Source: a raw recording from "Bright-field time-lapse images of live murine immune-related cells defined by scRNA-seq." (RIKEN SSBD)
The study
The depositors filmed single live mouse cells in bright field, then isolated each with an automated cell picker and profiled it by single-cell RNA sequencing, which gave its type. One set covers three cell lines (T cell, leukemia, hematopoietic progenitor); the other, including this movie, covers primary peripheral blood mononuclear cells (CD4+ T, CD8+ T and B cells).

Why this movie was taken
It is one of many recordings pairing a cell's label-free appearance with its sequenced type; it was not chosen for any event. The central cell is a primary B cell; any other cell in view would be of unknown type. No treatment, stimulus or control is recorded; medium, temperature and substrate are unknown. Single greyscale panel, Nikon Ti2-E, 20x, one focal plane; brightness is optical contrast and depends on focus, not a reporter. 30 frames, 1 min apart, 0 to 29 min. Field 32 x 32 µm, enlarged 4x (0.08 µm per pixel as shown, 0.32 originally), fixed contrast, no frames dropped or averaged. The crop appears re-centred on the cell each frame (inferred), so travel cannot be measured.

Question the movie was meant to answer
What do the outline, surface and internal texture of this B cell look like over 29 min, and do they change?

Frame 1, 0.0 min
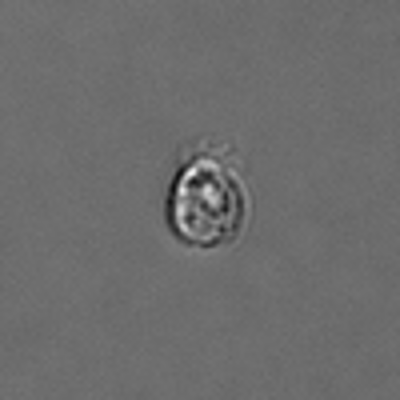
The system is a single primary mouse B cell, identified by sequencing after filming. In blood, most B cells are resting: a nucleus packed with clumped heterochromatin fills most of the cell, wrapped by a thin shell of cytoplasm holding a few mitochondria and other organelles. Beneath the membrane, an actomyosin cortex, tied to it by ERM proteins, supports short microvilli and confines the diffusion of the antigen receptors (PMC7073024). Local changes in cortical tension or actin assembly can push out ruffles, blebs or a leading edge within a minute or so, and one-minute sampling will show whether this unstimulated cell does so.

At the start, the cell is about 6 by 7 µm, the size expected of a small, non-blasting lymphocyte. It has a continuous, sharply bounded outline, which argues against lysis. It is slightly egg-shaped, and faint wisps lie beyond its narrower end, probably thin membrane projections, although attached debris or diffraction could look similar. Along one flank, a crescent separates the coarse interior from the outer edge; it may be a cytoplasmic pocket beside an off-centre nucleus, or a broad, low protrusion. The coarse internal patches fit clumped chromatin overlain by organelles, but bright field cannot separate them. One frame cannot tell whether the asymmetry is active polarity.

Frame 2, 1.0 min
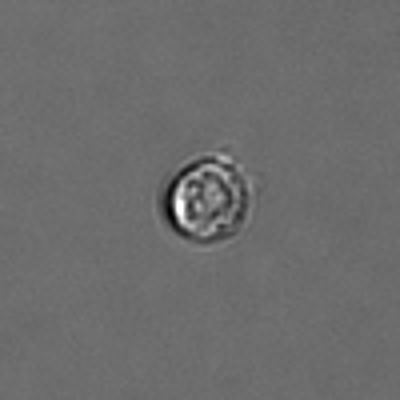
The B cell remodels its surface and rounds up within a minute, so its outline is not fixed. The narrow end has broadened, taking the cell from about 6.2 by 7.4 µm to 6.6 by 7.0 µm. Its projected area barely changes, which fits redistribution of the same contents better than swelling. Cortical actomyosin probably evened out its tension and drew the narrow end in, although a loosely attached cell that rolled or tilted could look similar.

The wisps beyond that end are largely gone, and a short, thick ridge now sits on the shoulder beside the crescent. If the wisps were membrane projections, they may have been retracted or folded into a small ruffle, since actin turns over within seconds to minutes. The crescent stays on the same flank with a more scalloped inner border, so it outlasts the rounding. The coarse interior has also rearranged, by organelle movement, nuclear rotation or a slight focus shift, which also probably strengthens the rim contrast.

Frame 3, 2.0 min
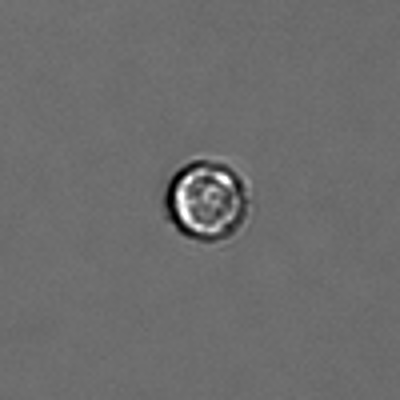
The B cell continues to round up, and its one-sided organisation largely collapses. It is now almost circular, with a slightly smaller footprint, and the ridge on its shoulder is no longer visible. The crescent has shrunk to a narrow strip, so it is less durable than I suggested at 1 min. That favours a low, retractable protrusion or mobile cytoplasmic pocket over a fixed asymmetry, although rolling could also hide it beneath the cell.

Probably actin assembly at that flank subsided and cortical myosin tension drew the surface toward a sphere. A rounder, taller cell bends light more strongly, which would help explain the heavier rim and brighter inner band; a focus shift could add to both. The smaller footprint therefore need not mean lost volume.

The interior sits more centrally and its coarse patches are rearranged, consistent with nuclear re-centring or rotation. A faint fringe remains on the former crescent side, and a tiny nub shows on the opposite flank, perhaps small membrane folds.

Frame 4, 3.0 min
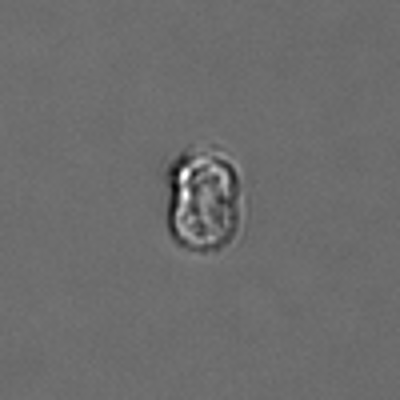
The B cell abruptly breaks its rounded shape and elongates, so the rounding was a passing phase, not a settled state. From nearly circular at about 6.5 µm, it becomes roughly 5.6 by 7.8 µm, with a shallow waist indented on both flanks. Actomyosin probably contracts as a band around the middle while the cortex yields at the ends; in other lymphocytes, such constrictions accompany amoeboid shape change and crawling. In the same minute the body shifts about 2.7 µm against the faint background texture, roughly along its new long axis, by far its largest step so far. That fits a single amoeboid lunge, although a stage movement or a push by the medium could add to it. Division is unlikely in so small a cell with no sign of preceding mitosis.

Rolling alone explains this poorly, because the cell is now narrower than its earlier circle as well as longer, with a new waist. The similar projected area again fits redistribution of contents. The coarse interior is drawn out along the long axis, suggesting that the nucleus deforms too. Small irregularities on one shoulder, at the end toward which the cell shifted, are probably membrane folds or short projections. The fainter rim at the end farther from them fits a lower cell edge, though focus could contribute. If the shift was crawling, the irregular end led, but one step cannot establish a front.

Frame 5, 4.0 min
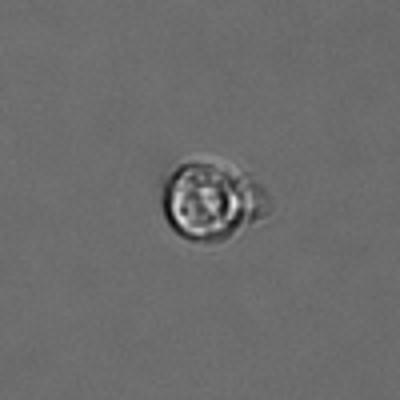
The B cell rounds up again and puts out a thin, one-sided protrusion, so its surface is cycling between shapes rather than settling into one. The body goes from 5.6 by 7.8 µm with a waist to nearly circular at about 6.5 µm, with a similar projected area. Losing the waist within a minute further weakens division as an explanation and fits a transient contraction that relaxed. An end-on tilt alone would not easily make the body wider than it was.

From one former flank, a faint, tapering veil extends about 2 µm. Its low contrast and lack of coarse texture suggest thin, organelle-poor cytoplasm. It is probably a small actin-driven lamellipodium or ruffle, though a trailing tail could look similar. The body moves only about 0.3 µm against the background texture in this minute, so the veil cannot be assigned to a front or a rear. It lies roughly across the former long axis, so that axis did not become a stable polarity.

The coarse interior is compact again, with patches rearranged, so any nuclear stretching was probably reversible.

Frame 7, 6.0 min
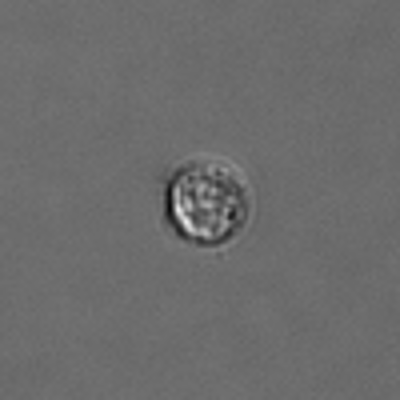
The B cell withdraws its thin veil within a minute and stays roundish for the next two frames, so the protrusion was a brief excursion rather than the start of a stable front. It was absent at 3 min, present at 4 and gone by 5, a lifetime under two minutes. This fits a ruffle whose actin disassembled while cortical tension drew the membrane back, though a retracting tail, or a fold turned out of focus, could look the same.

At 5 min the opposite flank carries a small, ragged projection, which is only a faint nub by 6 min. Surface activity therefore probably shifts around the cortex without one side winning, although rotation could have carried a single fold around.

The body is now about 6.3 by 6.9 µm, with no waist. Its rim is weaker, with a pale fringe outside it, on the shoulder next to the former veil site. The opposite flank has had the heavier rim since the start, through every change of shape, and another B cell on the same plate is heavier-rimmed on the same side. Lighting therefore probably contributes, and the difference need not mean a thinner cell edge. Interior patches have rearranged again, and a compact dark spot near that side could be an organelle or overlapping structures.

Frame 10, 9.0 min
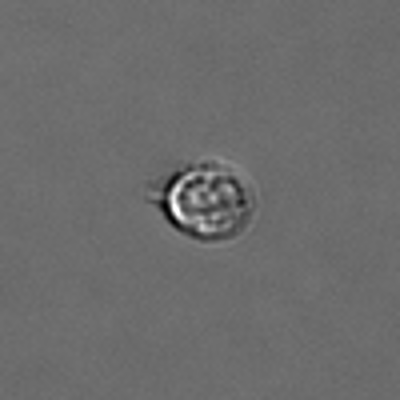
The B cell extends a narrow projection, loses it from view, then shows another on the same general flank, so its surface activity now looks more biased than scattered. A tapered spike stands there at 7 min, while a smaller pointed fold appears on the opposite flank; the spike is gone at 8, leaving a notch near its base. By 9 min a stalk about 1.5 µm long projects slightly farther along the first flank. Actin bundles could push out such spikes, and cortical pulling or a membrane tether to the substrate could also draw them out.

My 6 min view that no side was winning now looks too strong, since this flank also carried the ragged projection at 5 min, although the opposing fold shows that the other side is not inert. By 9 min the body is oval, about 6.6 by 6.0 µm, and tapers toward the stalk. This resembles a lymphocyte's uropod and cell body. The fainter rim opposite does not add evidence for a broad front, because that side has been fainter throughout. The body wobbles by less than 1 µm a minute against the background, so no direction of travel names a front or rear, and rotation remains possible.

The interior now shows a rounded, notched domain beside a coarse strip, perhaps an indented nucleus and organelle-rich cytoplasm.

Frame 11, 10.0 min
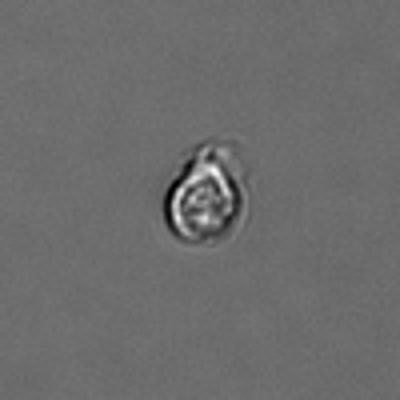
The B cell becomes pear-shaped within a minute, drawing part of its body into a tapering neck. It is now about 5.8 µm wide and 7.5 µm long including the neck, whose tip carries a small knob and a faint veil on one side. Unlike the earlier spike and stalk, this involves the body wall itself, so probably cortical contraction narrows that end while the cell's bulk gathers at the other. Traction on an adhesion at the tip could also stretch it. The body shifts about 1.5 µm, broadly toward the neck's side, which fits poorly with a cell simply backing away from a fixed tip, though part of that shift may be the bulk entering the neck's base.

The stalk seen at 9 min is gone, and the neck lies about a quarter-turn away, where small surface folds stood. Either a new site took over or the cell rotated, so the flank bias I proposed at 9 min is now less secure. The shape resembles a lymphocyte uropod, but the veil could equally be a ruffle at a front.

The coarse interior stays in the broad part and narrows slightly toward the neck, suggesting that the nucleus is excluded from it. The notched domain and strip are no longer distinct, which weakens my reading of an indented nucleus.

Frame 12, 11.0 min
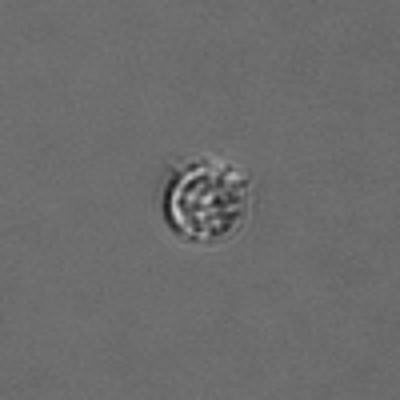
The B cell takes its neck back within a minute and broadens to a roundish 6.9 by 6.6 µm, so the pear shape was another brief excursion and not a stable uropod. Probably the contraction narrowing that end relaxed, or an adhesion at its tip let go, and cortical tension pulled the neck into the body. A neck turned toward the viewer could look similar.

The surface remains uneven. A ragged shoulder with a blunt lump now lies beside the former neck site, perhaps gathered membrane folds, a ruffle or a small bleb, while a faint short spike stands on the other side of that site.

The heavy rim persists only on the flank away from the lump, where it has been heaviest all along, and even there it is weaker than a minute ago. Opposite it, coarse patches reach almost to the edge. The cell may have flattened and carried organelles outward, but its footprint has not measurably grown, so a focus change or tilt explains the weaker rim about as well. The retained texture and contrast argue against lysis.

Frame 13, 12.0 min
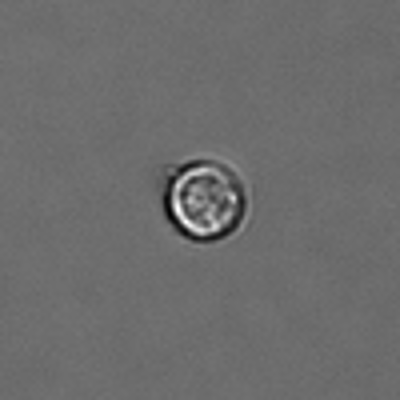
The B cell pulls its ragged shoulder in and rounds up to an almost perfect circle about 6.5 µm across, its most regular shape since 2 min. The lump has gone, so probably the local actin activity subsided and cortical actomyosin tension drew the loose membrane back over the body. The heavy rim now runs almost all the way round, fitting a taller, rounder cell that has lost its low or spread side, but a focus shift could add much of this and also soften the interior.

A small nub persists on the shoulder where the faint spike stood at 11 min, probably that spike shortened or folded. Its steady position argues against a large in-plane rotation, favouring true retraction of the lump, though tilt remains possible.

The interior has withdrawn from the edge into a compact, smoother central domain, with a few coarse patches still near the former lump side. This may be the nucleus re-centring with organelles beside it, which would make the 11 min outward spread temporary.

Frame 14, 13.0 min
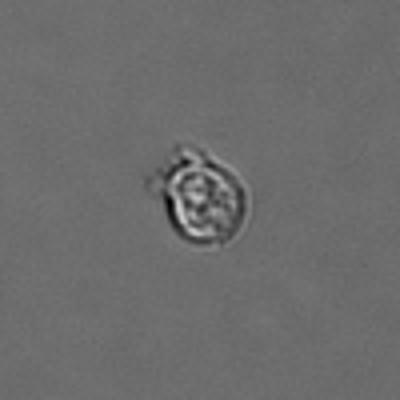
The B cell leaves its rounded state within a minute and puts out two projections from one end, so rounding was again only a pause. They flank the shoulder where the nub stood at 12 min: a stubby, ridged one about 1 µm long and a fainter wisp slightly longer. Local actin assembly probably pushed out these small ruffles or folds, although adhesion to the substrate could have drawn them out. Because the nub sat close to the 10 min neck site, this sector now looks repeatedly active, reviving a modest case for bias, provided the cell has not rotated.

The body is now oval, about 6.3 by 7.2 µm, and narrows toward the projections, probably as cortical tension draws in that end. At the broad end the rim weakens and coarse patches again reach near the edge, much as at 11 min. This fits renewed flattening and organelle movement there, though tilt or focus could contribute. The body moves only about half a micrometre against the background, within its usual minute-to-minute wobble, so the projecting end cannot be called front or rear.

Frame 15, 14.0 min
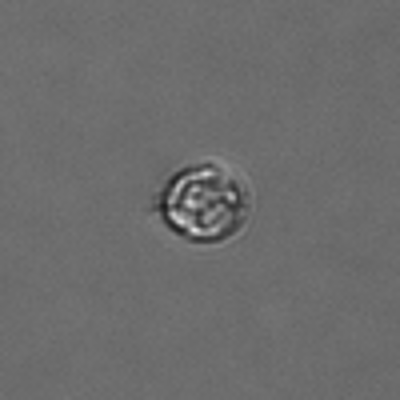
The B cell takes in its ridged projection within a minute while a pale sector widens on another shoulder, so no projection has yet built one stable end. The body rounds to about 6.8 by 6.4 µm, probably as cortical tension evens out. The fainter wisp is reduced to a short spike, perhaps the same membrane fold partly retracted.

On a shoulder away from that spike, the heavy rim breaks and a pale, texture-poor crescent about 1 µm wide lies outside the coarse interior. It is broader than the thin fringe seen there at 12 and 13 min, so it could be an organelle-poor lamella or ruffle pushed out by actin, or a shallow bleb. However, a pale fringe has marked this same shoulder since at least 4 min, and some of it is probably optical. The crescent is therefore weak evidence that activity has moved to a new site, and the modest bias I revived at 13 min neither gains nor loses much.

The patches inside have regrouped into short strips and spots, one beside the rim break, which fits organelle movement or nuclear rotation; bright field cannot distinguish these.

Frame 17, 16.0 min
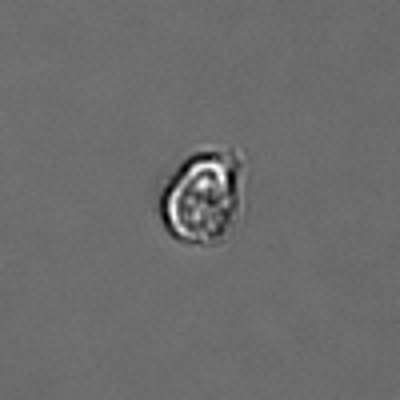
The B cell first flattens or tilts on one side, then elongates sharply within the next minute. At 15 min it is still roundish, about 6.3 by 6.7 µm. The old spike is gone, the pale crescent has narrowed, and coarse patches reach almost to the edge there, so organelles have probably moved into that margin or the thin membrane was drawn in. By 16 min the body is an oval of about 5.5 by 7.6 µm, tapering toward a short, knobbed projection in roughly the former crescent sector.

Cortical actomyosin probably squeezed the flanks, while actin assembly or a substrate attachment drew out the tip; the shape alone cannot tell front from rear. The heavy rim now wraps the narrow end and one flank, fitting a steeper surface, though focus may add contrast. Coarse patches crowd the broad end and a smoother area lies toward the taper, perhaps from nuclear displacement. A small rim gap opposite the taper, present at both times, could be a membrane fold and argues against a large in-plane rotation.

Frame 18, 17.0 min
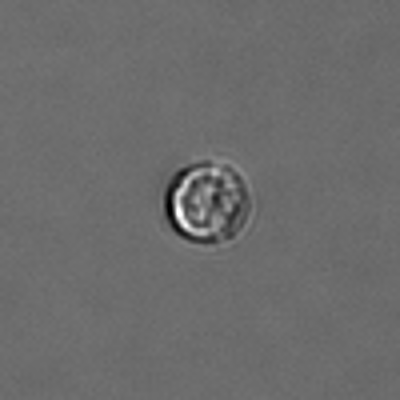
The B cell loses its elongated shape within a minute, rounding to about 6.8 by 6.6 µm. The knobbed projection and taper are gone, so that axis was again temporary. Probably the squeeze on the flanks relaxed, and the tip retracted as its actin disassembled or its attachment let go.

The cell now has two unlike halves. One flank keeps a heavy rim; on the other, coarse patches reach outward and a pale, texture-poor margin under 1 µm wide borders them. This could be a low, lamella-like edge with organelles moving in behind it, much as suggested at 11 and 14 min, but the footprint has not measurably grown, and tilt could mimic it. The heavy rim has lain on the same flank since the first frame, through rounding, elongation and neck formation, and another B cell on this plate is heavier-rimmed on the same side. Uneven lighting is thus at least as likely as a lasting asymmetry of the cell, which may only add to it.

The rim gap I called a possible fold at 16 min now has a counterpart across the cell, so both more likely mark where the heavily and weakly rimmed sides meet.

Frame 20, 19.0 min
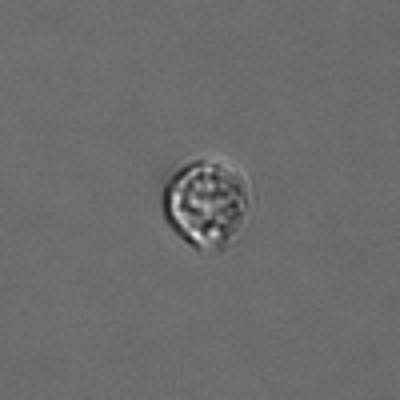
The B cell passes through a nearly round pause, then draws one end into a blunt taper. At 18 min it is about 6.7 µm across, its coarse interior sits back from the weakly rimmed flank, and a smooth margin about 1 µm wide lies there, as expected of organelle-poor cytoplasm. By 19 min it is roughly 6.7 by 7.2 µm. The heavily rimmed flank has straightened toward the taper, probably as cortical actomyosin pulls it taut, though an attachment at the tip could also stretch it.

A faint veil covers the shoulder away from the taper, perhaps a small actin-driven lamella, and coarse patches again reach the edge beside it. A pale fringe has marked that shoulder in most frames, so only its apparent broadening is new. The projected area does not measurably increase, so the taper needs redistribution of the same contents rather than swelling or general spreading. The heavy rim stays on the flank it has occupied since the first frame; because lighting may set its position, it cannot rule out rotation of the cell.

A compact bright-and-dark pair near the taper could be a vesicle or a membrane fold.

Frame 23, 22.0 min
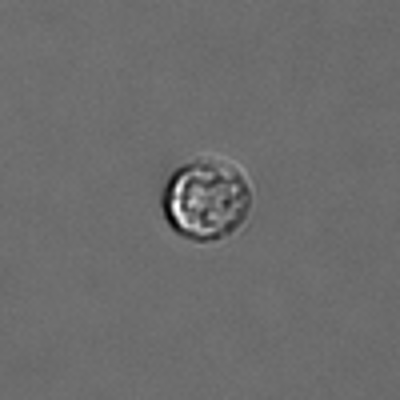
The B cell withdraws its blunt taper within a minute, then stays roundish through 22 min, one of its quieter stretches. By 20 min the body is about 6.6 by 7.0 µm, so the taper was another short-lived shape. Probably the contraction narrowing that end relaxed, or its attachment released, and cortical tension pulled it in. The bright-and-dark pair went with it, favouring a membrane fold over a lasting vesicle, though focus or movement could hide one.

The rim closes round most of the cell at 20 min, leaving a thin pale fringe on the usual shoulder. The rim then breaks there at 21 and 22 min, and the pale margin is slightly broader, still under 1 µm. Its brightness scarcely changes, so this could be a small ruffle or lamella re-forming, or only a slight tilt beside a standing optical fringe. The heavy rim remains opposite throughout, as it has since the start, so these frames add little to the case for cell polarity.

The interior first rearranges into a smoother domain, then shows a notched border facing the margin, perhaps an indented nucleus or merely regrouped organelles.

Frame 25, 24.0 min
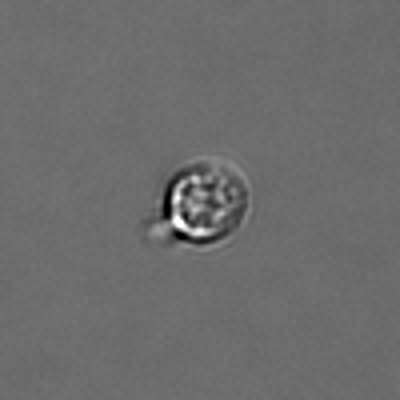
The B cell briefly pinches its outline, then rounds up and puts out a projection opposite its pale margin. At 23 min it narrows to about 6.2 by 6.8 µm. The heavily rimmed flank straightens and a small cleft and fold appear at one end, probably as cortical actomyosin contracts locally and buckles the membrane. By 24 min the cleft is gone and the body is nearly circular again, about 7 µm across, so this indentation was another short-lived contraction.

The new projection is blunt and smooth, nearly 2 µm long, and interrupts the heavy outer rim. It rises from the flank that bore the spike at 7 min and the stalk at 9, although other sites were active between. It could be a bleb inflated where membrane detached from the cortex, an actin-based protrusion, or a small uropod-like tail; its blur suggests it lies partly out of focus. Attached debris could also look similar. The body moves only about 0.4 µm against the background as it appears, so it is not being left behind by a travelling cell.

The pale margin on the usual shoulder has been there in most frames and is probably partly optical. The pairing of margin and projection therefore only weakly resembles front-rear polarity, and one frame cannot show that it lasts.

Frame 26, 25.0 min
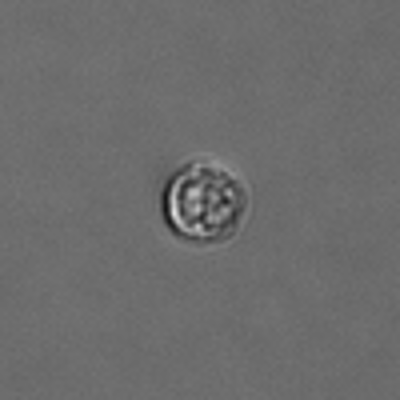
The B cell loses its blunt projection within a minute while its body stays nearly circular, about 6.8 µm across. Absent at 23 min and gone again by 25, the projection lasted under two minutes. This fits a bleb whose membrane regained an actomyosin cortex and was pulled in, a process that in other cells takes about 1-2 min (PMC4632591), or a small tail that retracted. The heavy rim now runs unbroken across its base, with no stump or notch, so debris that drifted off or a move out of focus would look the same.

The front-rear resemblance I raised at 24 min therefore did not last. The heavily rimmed flank keeps its position, as it has since the first frame, but that is probably partly lighting and says little about the cell. Its rim is less heavy than a minute ago, coarse patches reach closer to the opposite edge, and the pale margin there remains, if anything broader. The cell may have flattened slightly and let organelles move outward, although a focus shift could produce much of this. The patches now form two groups divided by a darker seam, perhaps a nuclear indentation or just regrouped organelles.

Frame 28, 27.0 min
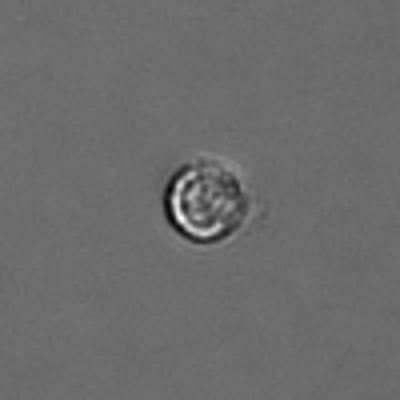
The B cell keeps its body nearly round while the pale margin persists on its usual shoulder and gains a sharper end. At 26 min the body is slightly oval, about 6.9 by 6.5 µm, with coarse patches reaching the weakly rimmed edge. By 27 min it is about 6.8 µm across, and a smooth veil up to about 1 µm wide ends in a small step at the flank. The margin is no brighter or wider than at 25 and 26 min, so little suggests regrowth. The step hints at a real membrane edge, perhaps a thin actin-supported ruffle or lamella, within a fringe that is partly optical.

The heavy rim on the opposite flank strengthens, fitting a rounder, taller surface, though focus could produce the same change. The interior is finer and more compact there, and the two groups and seam seen at 25 min are gone, which favours regrouped organelles or a turning nucleus over a fixed indentation.

A faint speck nearly 2 µm beyond the weakly rimmed edge could be the tip of a thin projection, but no stalk is visible, so debris is equally possible.

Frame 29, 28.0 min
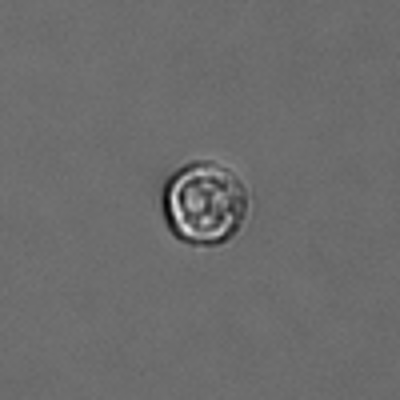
The B cell becomes nearly circular, about 6.9 µm across, and the pale margin on its shoulder thins within a minute. A heavier rim now runs over that shoulder, with no step or loose fold left behind. If the margin was a thin ruffle, its actin probably disassembled and cortical actomyosin tension pulled the membrane back into the body. A small tilt or focus shift would close the rim in the same way, and the rim closed similarly when the cell was round at 12 and 20 min.

The unevenness shrinks but does not vanish: a fainter sector about 1 µm wide remains on the flank beside the former veil, interrupting the inner band. The opposite flank keeps its heavy rim and is slightly straightened, perhaps by local cortical tension.

The interior regroups into broader, smoother domains separated by a dark seam. This could be a turned or indented nucleus, or organelles newly clustered around it; focus could also merge fine texture. The speck beyond the weakly rimmed edge is gone, so it was either a briefly visible projection tip or passing debris.

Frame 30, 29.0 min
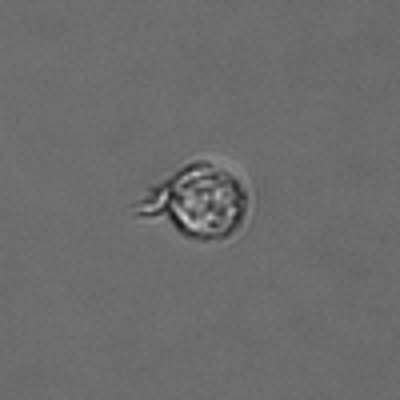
The B cell ends the recording by drawing out the longest projection of the movie, so it is still remodelling its surface at 29 min. Within a minute, a narrow, kinked stalk about 3 µm long emerges from the heavily rimmed flank, while the body shrinks in outline from about 6.9 to 6.3 µm and tapers toward its base. The body moves only about 0.2 µm against the background texture in that minute, so the stalk was not drawn out by the body retreating from a held membrane tether. More likely the cell extended it, by actin assembly or by squeezing cytoplasm into a uropod-like tail as cortical actomyosin narrowed that end. A long fold swinging into view or focus remains possible.

The coarse interior stays in the body, suggesting that the stalk excludes the nucleus. A pale band about 1 µm wide fringes the opposite side, perhaps partly a thin lamella, but a pale fringe has marked that shoulder in most frames and is probably largely optical.

The stalk arises from the same flank as the spike at 7 min, the stalk at 9 and the blunt projection at 24. This modestly supports a favoured site for narrow projections, despite others elsewhere at 4, 10, 16 and 19 min. Over 29 min, outline and texture changed repeatedly, with no visible lysis or division.

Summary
A small primary B cell keeps reshaping its surface while its body remains intact. The likely machinery is a contractile actomyosin cortex that rounds the cell, opposed by local actin assembly, membrane release or substrate attachment that produces projections; none of these was labelled. From a 6 by 7 µm egg shape at 0 min, the cell rounded by 2 min, elongated with a waist at 3 while shifting about 2.7 µm, and was round with a thin veil at 4. It formed a spike at 7 min, a stalk at 9 and a pear-shaped neck at 10, rounded at 12, and put out two projections at 13. It elongated again at 16 and tapered at 19. Most shapes lasted under two minutes. From 20 to 28 min the body stayed mostly round, apart from a pinch at 23 and a blunt projection that came and went at 24. The cell ended at 29 with a kinked stalk about 3 µm long. Coarse contents stayed in the body.

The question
Partly answered. The outline clearly changes: compare the egg at 0 min, the near-circle at 12, the oval with two projections at 13, and the stalked cell at 29. The surface alternates between smooth and carrying folds, veils or stalks, most lasting one or two frames. The interior is coarse throughout and its patches rearrange, but bright field in one focal plane cannot separate chromatin, organelles, rotation and focus. The heavy rim lies on the same flank in all 30 frames, with a pale fringe opposite in most, and another B cell on the same plate is heavier-rimmed on the same side while it changes shape. Much of this asymmetry is therefore probably lighting, not polarity. Judged against the faint background texture, the body makes one clear step, at 3 min, and then stays within about 3 µm, so sustained migration is not seen; any stage movement would add error. One cell cannot define B-cell appearance: of three other B cells checked, one also formed waists and stalks, one elongated and later rounded, and one stayed round.

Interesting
1. The cell rounds up between shape excursions, perhaps because cortical tension repeatedly overcomes local protrusion. I am confident of the repeated rounding, but not of its cause or any regular rhythm. Faster imaging with an actin reporter, with and without mild myosin inhibition, would test it.

2. Narrow projections recur on one flank (5, 7, 9, 14, 24 and 29 min), while others arise elsewhere (4, 10, 11, 16 and 19 min). The bias is marginal, and successive projections may not be independent, so weak polarity is only a hint. The pale margin opposite cannot support it, because it is present in most frames and is probably partly optical. Uncropped tracking, rotating the dish and labelling phosphorylated ERM proteins, which gather at uropods (PMC7073024), would test it.

3. The final stalk may be a uropod-like tail or an actin-driven extension. It forms within a minute, lacks the body's coarse texture, and appears while the body moves only about 0.2 µm, which argues against a tether drawn out by a retreating cell. Its identity is still open. Membrane and actin labels, interference reflection imaging of contacts and a non-adhesive substrate would help decide.

